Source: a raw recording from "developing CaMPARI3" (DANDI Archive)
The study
CaMPARI is a fluorescent calcium sensor that violet light converts permanently from green to red while calcium is high. It also dims reversibly on binding calcium, the opposite sign to GCaMP. To develop CaMPARI3, the authors expressed CaMPARI1 and candidate variants in mice with viral vectors and compared them by two-photon imaging.

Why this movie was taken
It is one of many such recordings, here of the original CaMPARI1 (local AAV injection; mouse C13, P60), in primary visual cortex, 125 µm deep by the recording's name, 950 nm excitation. Whether stimuli were shown, and any photoconversion timing, are not stated. Left: fluorescence; active neurons should darken. Right: same area, dimming below each pixel's 85th percentile in the clip, in noise units, shown white. 150 frames, about 0.27 s apart, 0 to 39.73 s; raw frames 338-1537 of 9640, 8 averaged per frame, smoothed in time and space, so fast events are blurred. The excerpt was placed using the authors' traces, so it is not a random sample. Motion and bleaching are uncorrected; movement, stray light, vessel shadows and noise mottle can also show. Scale not recorded.

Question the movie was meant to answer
Does CaMPARI1 fluorescence report calcium changes in cortical cells in vivo, and if so where, when and for how long?

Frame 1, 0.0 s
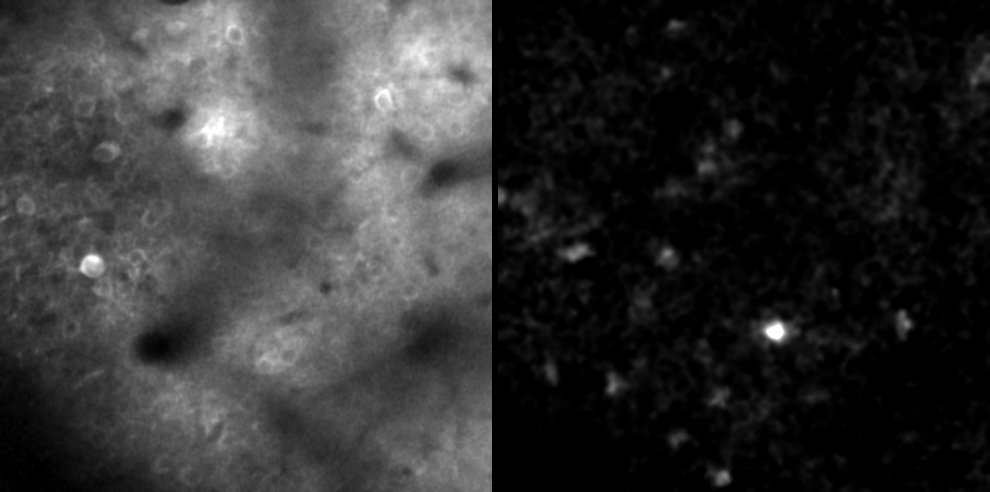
These are neurons of the mouse primary visual cortex, at a depth that is probably upper layer 2/3, expressing CaMPARI1 from a virus. Many somata appear as rings because the sensor fills the cytoplasm and is largely kept out of the nucleus. The haze between them is probably dendrites and axons, and the dark bands and patches are probably blood vessels and their shadows. One soma on the left is bright and filled, perhaps a cell whose nucleus has taken up sensor, as happens in some strongly expressing or unhealthy neurons.

When a neuron fires, calcium enters mainly through voltage-gated channels, and pumps and exchangers then clear it. Calcium-bound CaMPARI1 dims reversibly, so a spiking cell should darken and then recover. The recording tests whether that dimming can be seen in living cortex.

Most of the tissue is near its bright, low-calcium level. One compact, soma-sized site, at the edge of a cluster of ring-shaped cells, is already strongly dimmed, consistent with a neuron holding high calcium; its onset precedes the clip. Several fainter spots may be weaker activity. The one beside the filled soma could equally come from slight movement of that bright edge. Recovery in place would support calcium.

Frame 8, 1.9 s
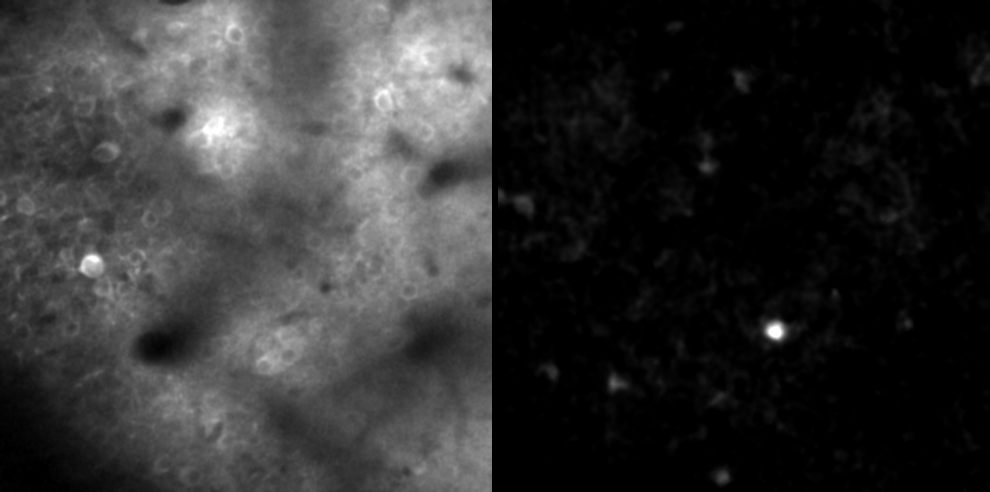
The strongly active neuron beside the ring-cell cluster still has high calcium after almost 2 s. Its dimmed spot stays put and soma-sized, tightening only slightly as the weak halo around it fades. Calcium from one brief spike would normally be falling by now, so the cell is probably still firing or was driven hard just before the clip. Slow calcium release by the sensor could also stretch the signal. Since its surroundings change while it holds, a field-wide artifact is unlikely to explain it.

Several weaker sites recover over roughly 1 to 1.5 s, including one soma-sized patch to the right of the filled soma, which could be a small calcium transient clearing. The background mottle fades over the same period, however, so part of this may be a shared cause such as tissue settling or falling neuropil activity. The spot beside the filled soma fades together with nearby streaks, which favours movement there. A faint new site near the top is too recent to interpret.

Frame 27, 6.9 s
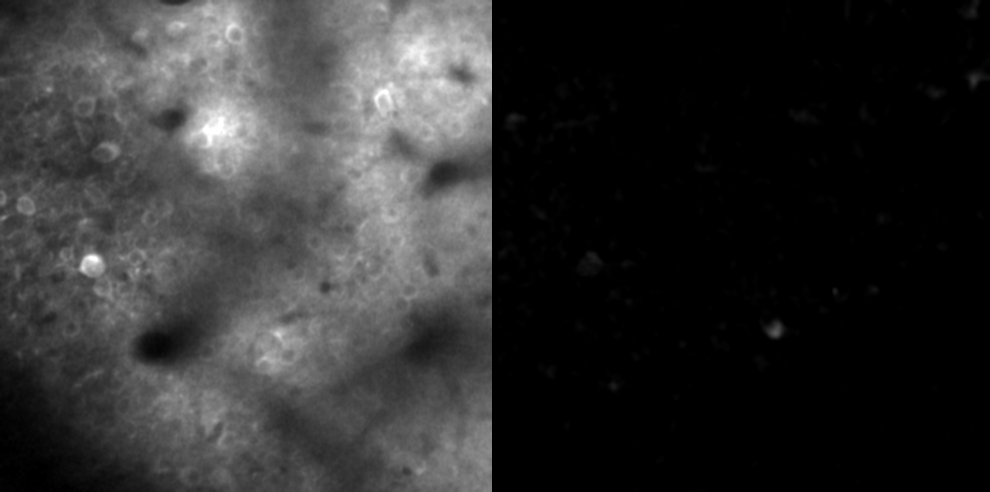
The strongly active neuron is now recovering from its high-calcium state. Its fluorescence, about 29% below its clip maximum at the start, climbs to about 11% below by 6 s and then hardly changes until 6.9 s, while the dimmed site stays soma-sized and in place. This is the recovery expected when calcium influx slows, pumps and exchangers clear the cytosol, and CaMPARI1 gives up its calcium and brightens again. Bleaching would deepen the apparent dimming, so it cannot explain this. Purified CaMPARI1 releases calcium at 0.29 per second, a half-time near 2.4 s [PMC6202339]. The neuron needs more than 3 s to lose half its dip and then pauses, so tapering firing probably adds to slow sensor release.

A soma-sized site near the top peaks at about 2.1 s and fades by about 4 s, possibly a brief calcium transient. The weak site within the bright cell cluster fades by about 5.5 s, as does the diffuse mottle, so falling neuropil activity or tissue settling remains possible for these.

At 6.9 s a faint patch appears over the filled soma. The cell dims by a few percent on all sides, so a sideways shift is unlikely, but a small calcium rise or a depth change could do it.

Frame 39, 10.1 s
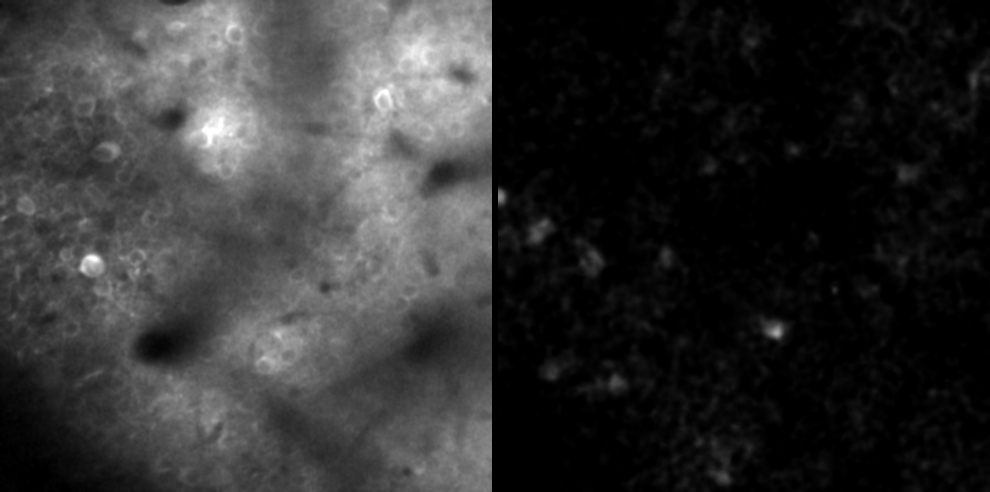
The strongly active neuron continues to recover, and then dimming returns across much of the tissue. Its fluorescence reaches about 7% below maximum by 8.5 s, so the residue noted at 6.9 s was not a stable plateau, and calcium was probably still being cleared. From 9.1 s the same site dims again, to about 15% by 10.1 s, which could be renewed firing.

Several soma-sized sites on the left, some below the filled soma, dim together with it over about 1 s, while diffuse mottle rises. Network-wide synaptic drive could do this by recruiting many neurons and their neuropil at once. A sideways tissue shift is an unlikely cause: a ring-shaped cell at the field edge nearly disappears, yet neighbouring structures are displaced by much less than the width of a soma's ring. The filled soma also dims over its whole body, not along one edge. A change in depth could still darken many cells together, so calcium is not yet proven. Recovery of individual cells at different rates would support it, whereas a joint return would leave both explanations open.

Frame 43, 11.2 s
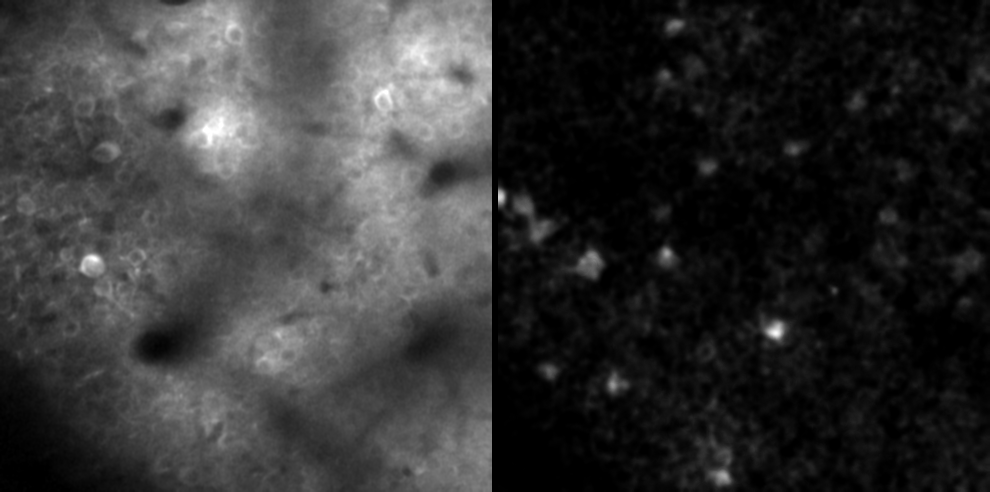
Neurons across the field are now probably raising calcium together, with the strongly active neuron deepening its renewed response. Its dimming grows through 11.2 s without moving, while sites to the right of and below the filled soma strengthen and compact sites appear in the upper tissue. This pattern fits a shared burst of synaptic input, with each cell's calcium reflecting how strongly it fires. Diffuse dimming also rises, as it would if dendrites and axons were active too.

Calcium now looks likelier than movement for some cells. A ring-shaped cell near the left edge visibly darkens in place as its signal grows. The filled soma dims across its whole body without any sideways displacement, more than the tissue around it, although its slow course and sensor-filled interior make calcium there hard to tell from a change in depth. Some sites grow faster than others, as expected if cells fire differently. A small shift in depth could still dim many cells together, so recovery remains the test.

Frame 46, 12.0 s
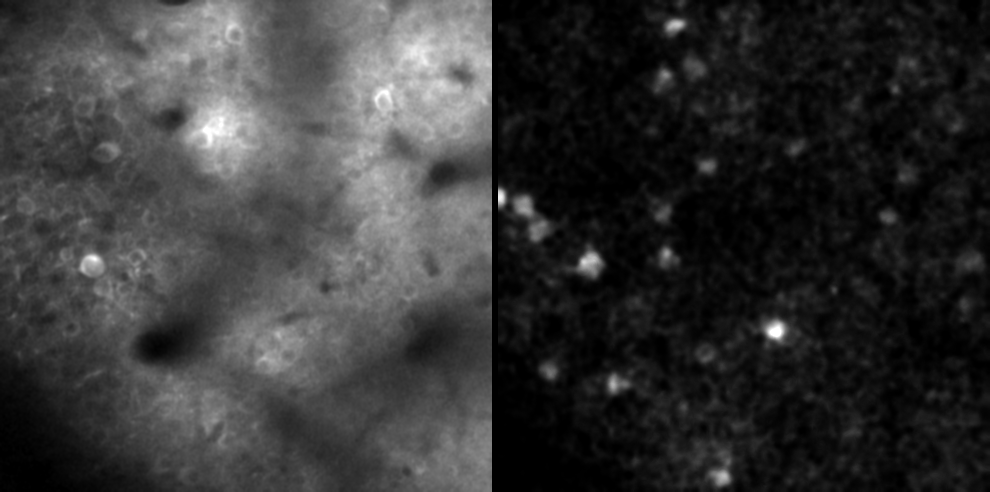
Many neurons are still accumulating calcium, but they no longer change in step, as expected if shared input drives each cell differently. The strongly active neuron keeps deepening in place and again nears the top of the display range, so its second response now looks comparable to its first. Somata near the left edge and in the upper tissue also strengthen and become more compact, while the site to the right of the filled soma weakens slightly and two faint sites in the upper right fade. Their firing has probably slowed while their neighbours' continues.

One weaker cell, left of the ring cluster, now dims as a closed ring. That is the pattern expected when calcium binds sensor in the cytoplasm around a nucleus that contains little of it. A sideways shift would more likely leave a crescent, although a change in depth could still produce a ring. The differing trends favour calcium, but most cells have yet to recover.

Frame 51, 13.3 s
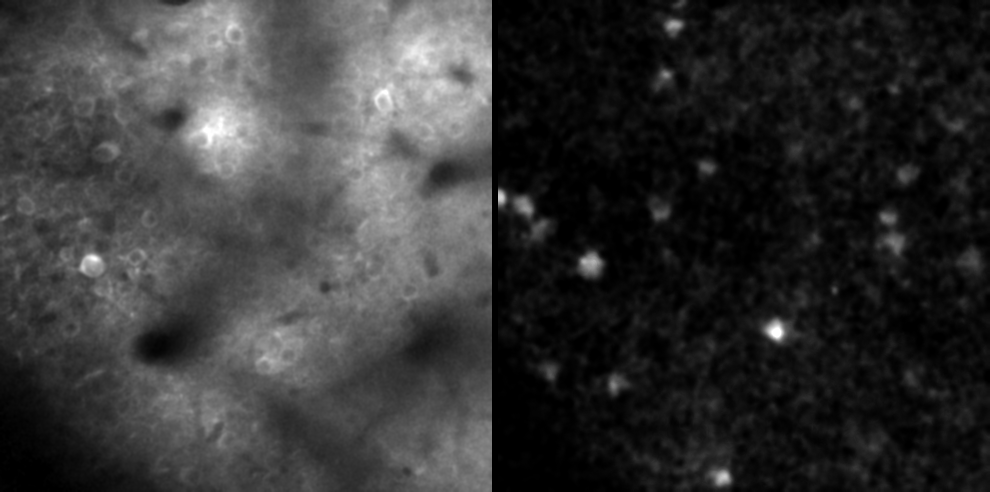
Neurons are now leaving the shared active state at their own rates, which is the recovery that earlier notes set as the test for calcium. The cell to the right of the filled soma, deepest at about 11.6 s, loses half of its roughly 20% dip by 13.3 s, and the ring-shaped response left of the ring cluster is largely lost by about 13 s. Cells below the filled soma and near the left edge have only just begun to recover, with one ring-shaped soma there brightening again in place. The strongly active neuron peaks at about 12.7 s and is still near its deepest, so its calcium probably remains high.

Meanwhile, a group of sites on the right strengthens until about 13.1 s, including one that emerges around 12.5 s, perhaps neurons recruited later. Neighbours ending and starting at different times argue against a single tissue shift, although local depth changes remain possible. The filled soma is deepest at about 12.5 s, dimming by about 14% over its whole body without moving sideways. That fits a slow calcium rise in a sensor-filled cell, but a depth change is not excluded.

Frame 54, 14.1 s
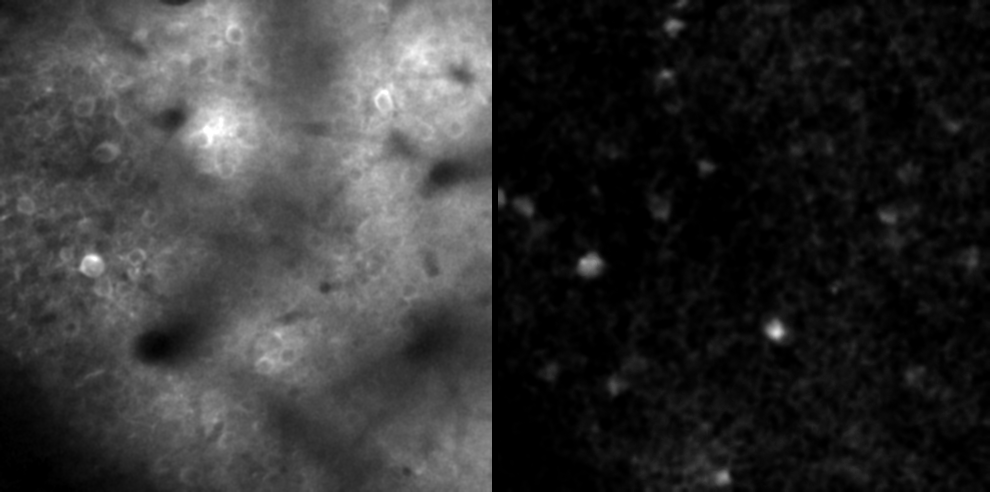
Most of the responding neurons are now recovering, so the shared active state is probably ending as synaptic drive falls and calcium is cleared. On the right, the lower of two neighbouring responsive sites loses more than half of its signal by 14.1 s while the upper one recovers more slowly, and left-edge sites and those below the filled soma also weaken. The right-hand group, which was strengthening at about 13 s, thus starts to fall within roughly a second, which suggests a brief bout of firing there rather than lasting recruitment.

The strongly active neuron has also turned toward recovery. Its dip shrinks from about 23% to 18% between 13.3 and 14.1 s, and the site stays compact and in place, so calcium is probably falling there although much of the sensor is still calcium-bound.

Diffuse mottle falls too, consistent with quieter neuropil. Because so many sites decline together, however, tissue settling back could contribute. The filled soma retains most of its signal and remains ambiguous.

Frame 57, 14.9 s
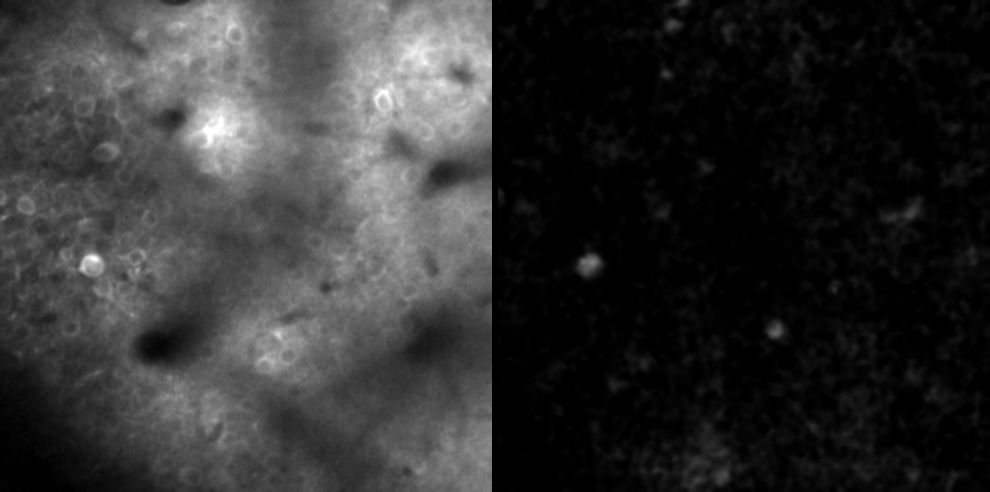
The strongly active neuron keeps recovering: its dip shrinks from about 18% to just under 12% in about 0.8 s, without moving, and roughly half of its peak dip remains. Its firing has probably stopped or slowed sharply, letting pumps and exchangers clear calcium and the sensor brighten. Half of the peak is lost in about 2 s, compared with more than 3 s in its first recovery. That is close to the release half-time of purified CaMPARI1, about 2.4 s [PMC6202339], so sensor unbinding may now set much of the pace, whereas the earlier, slower decline probably reflected continued firing.

Sites near the left edge, below the filled soma and in the upper tissue also weaken toward background, and the left-edge ring-shaped soma brightens again. Tissue settling could add to this joint return. The filled soma loses little of its signal and now outlasts the others, which fits sustained calcium or a lasting small change in depth.

On the right, one responsive site weakens while a curved streak beside it strengthens slightly. That could be a neighbouring cell or process becoming active, but its edge-like shape makes movement equally plausible.

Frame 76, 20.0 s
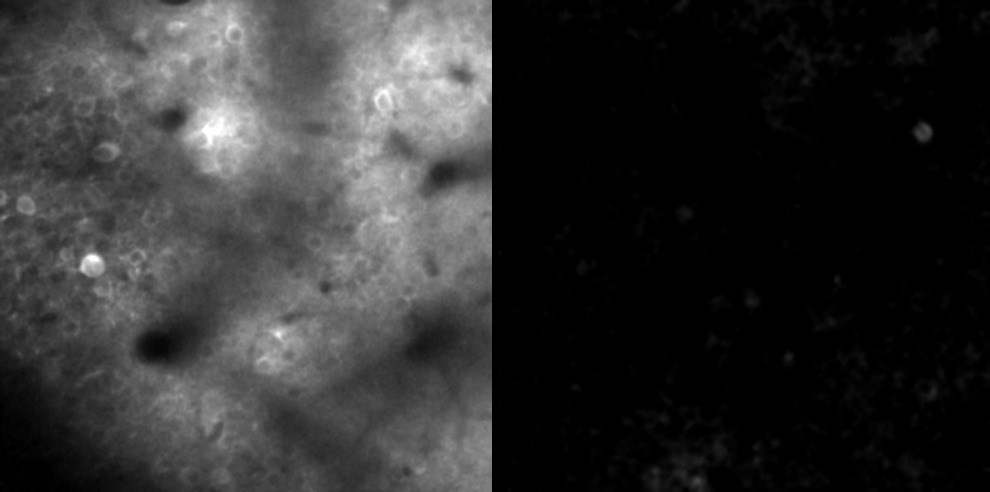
The cortex settles into a quiet, low-calcium state, and then one new neuron responds alone. The strongly active neuron loses its remaining signal gradually, with about 5% dimming left at 17.6 s and essentially none by 19.5 s, and a bright spot returns at its site. This tail decays over 3 to 4 s, about the rate at which purified CaMPARI1 releases calcium [PMC6202339], so sensor unbinding could account for it, though sparse late spikes could add. The filled soma fades unevenly, reaching background by 20.0 s, still ambiguous.

At 20.0 s a cell in the upper right dims as a compact ring, absent at 19.2 s, where a ring-shaped soma was visible before. With little else changing, a private burst of firing is likelier than tissue movement, and the ring fits calcium binding cytoplasmic sensor around a sensor-poor nucleus.

Some somata, especially near the top, look sharper or differently shaped than at 14.9 s, so a small depth change may also contribute to the field-wide fall in mottle.

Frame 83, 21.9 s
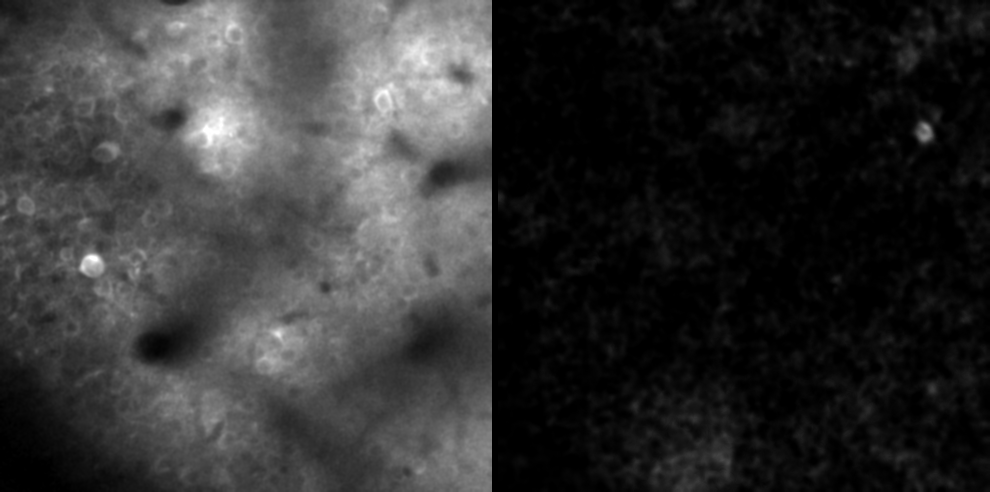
The upper-right neuron still appears to hold high calcium through 21.9 s. Its dimmed ring stays in place, holding near 10 to 11% and then deepening slightly to about 13%, while most other somata remain quiet, so the signal is not a brief flicker and a private, continuing bout of firing is likely. Slow calcium release by the sensor could prolong the signal, but would not by itself deepen it. A faint patch starts to form against it from about 21.4 s, perhaps a neighbour beginning to respond.

At the edge of the lower ring-cell cluster, a weak site over a ring-shaped soma strengthens until about 20.5 s and is gone by 21.6 s. That could be a small calcium transient that is quickly cleared, but its outline spreads and changes as it fades, so slight movement remains possible. Two fainter sites above that cluster also fade by about 20.8 s.

Diffuse dimming rises across the field from about 21 s, most strongly near the lower edge. Renewed neuropil activity could contribute, but the lower patch ends along a straight border that does not follow tissue, favouring an imaging cause there.

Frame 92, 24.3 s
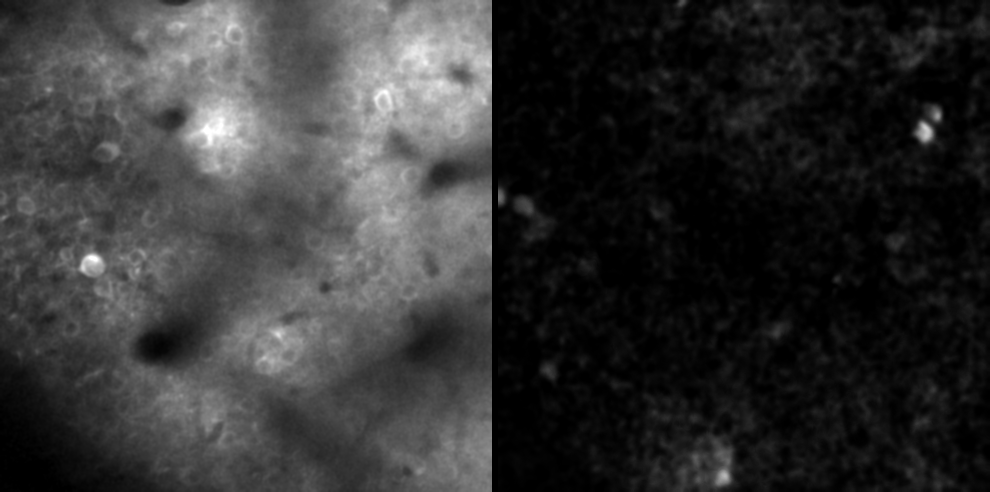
The upper-right neuron keeps its calcium high for more than 4 s, and an adjacent cell now joins it. The first cell's dimming deepens to about 17% at 22.9 s and then holds. Its ring fills in, perhaps because calcium also reaches a little nuclear sensor, although smoothing of a stronger signal could do the same. The neighbour's dimming becomes clear from about 22 s, mostly grows by 23 s and then holds in place. Shared input or a synaptic connection could recruit it, but this movie cannot tell which. The staggered onsets, with both sites fixed, favour separate bouts of firing over tissue movement.

The ring-shaped soma near the left edge, which responded during the earlier shared event, dims again from about 22 s, and the site at the very edge joins it. A compact site near the lower edge also deepens strongly from about 22 s. It lies by the straight border noted earlier, but it dimmed at this exact place in the shared event, so a neuron responding again is likelier than an imaging cause. From about 24 s the strongly active neuron's site dims weakly too. Together with rising diffuse dimming, this suggests a second shared rise in activity.

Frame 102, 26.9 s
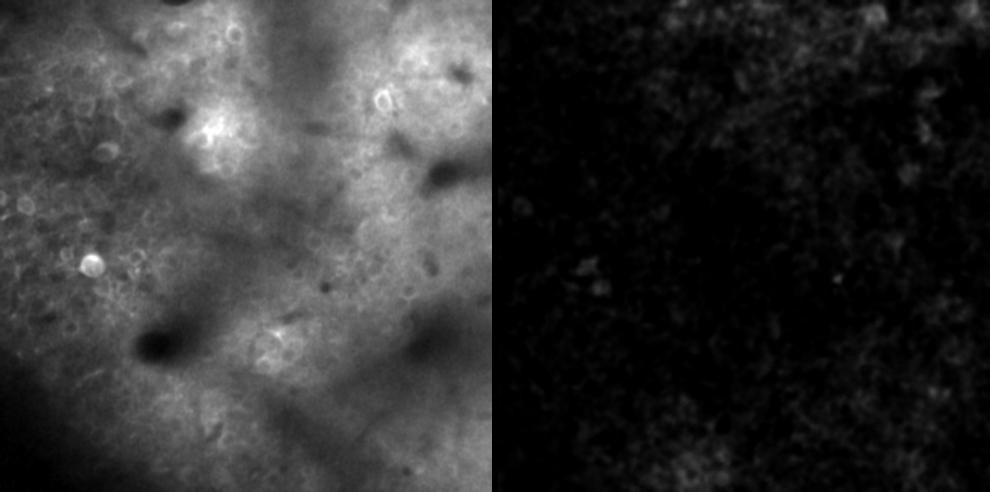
The second shared rise peaks at about 25 s and then ends, probably because synaptic drive falls. The strongly active neuron takes part weakly, dimming in place to about 11% at 25.1 s before recovering to about 6% by 26.9 s, much less than in its first two responses. The compact lower-edge site, about 21% dim at 24.8 s, recovers steeply from about 25.5 s, and the ring-shaped soma near the left edge fades as well.

The upper-right pair is recovering too. The later-recruited neighbour weakens first, from about 24.8 s. The first cell stays near its deepest until about 25.3 s, then loses about half of its signal by 26.9 s. That decay is as fast as the sensor's own release would allow, so the steady plateau before it probably needed continued firing.

A small tissue shift may contribute: an elongated streak appears above the upper-right pair, and faint patches return at the filled soma and just below it. New sites near the top, one of them in the upper-right corner, strengthen while others fade and could be cells starting to respond.

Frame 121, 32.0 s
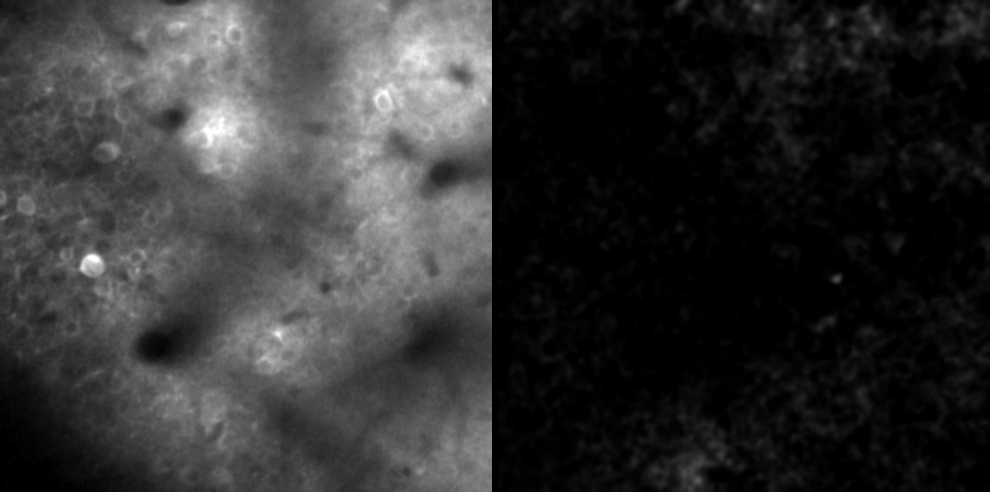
The cortex stays mostly in a low-calcium state, broken by brief responses in a few separate cells. A site in the upper-right corner, already rising at 26.9 s, dims to about 14% at 27.7 s and recovers over the next 3 s, while other weak sites near the top fade. A soma-sized site below the recovering upper-right pair dims most strongly at about 29.5 s, loses much of its signal by 30.4 s and is nearly gone by 31.5 s. A cell at the edge of the lower ring-cell cluster dims as a faint ring at about 29.5 s and recovers by 31 s. It is the ring-shaped soma that dimmed weakly at 20.5 s, and its return in the same place favours calcium there. A short burst of spikes, then calcium clearance, would give this shape. The last two peak together with a small rise in diffuse mottle, so slight movement remains possible, especially for the one beside a vessel shadow.

The filled soma and the site below it return to background by about 29 s, settling neither explanation.

A spot much smaller than a soma persists and strengthens slightly through 32.0 s. It could be an active process, but drift or bleaching is as likely.

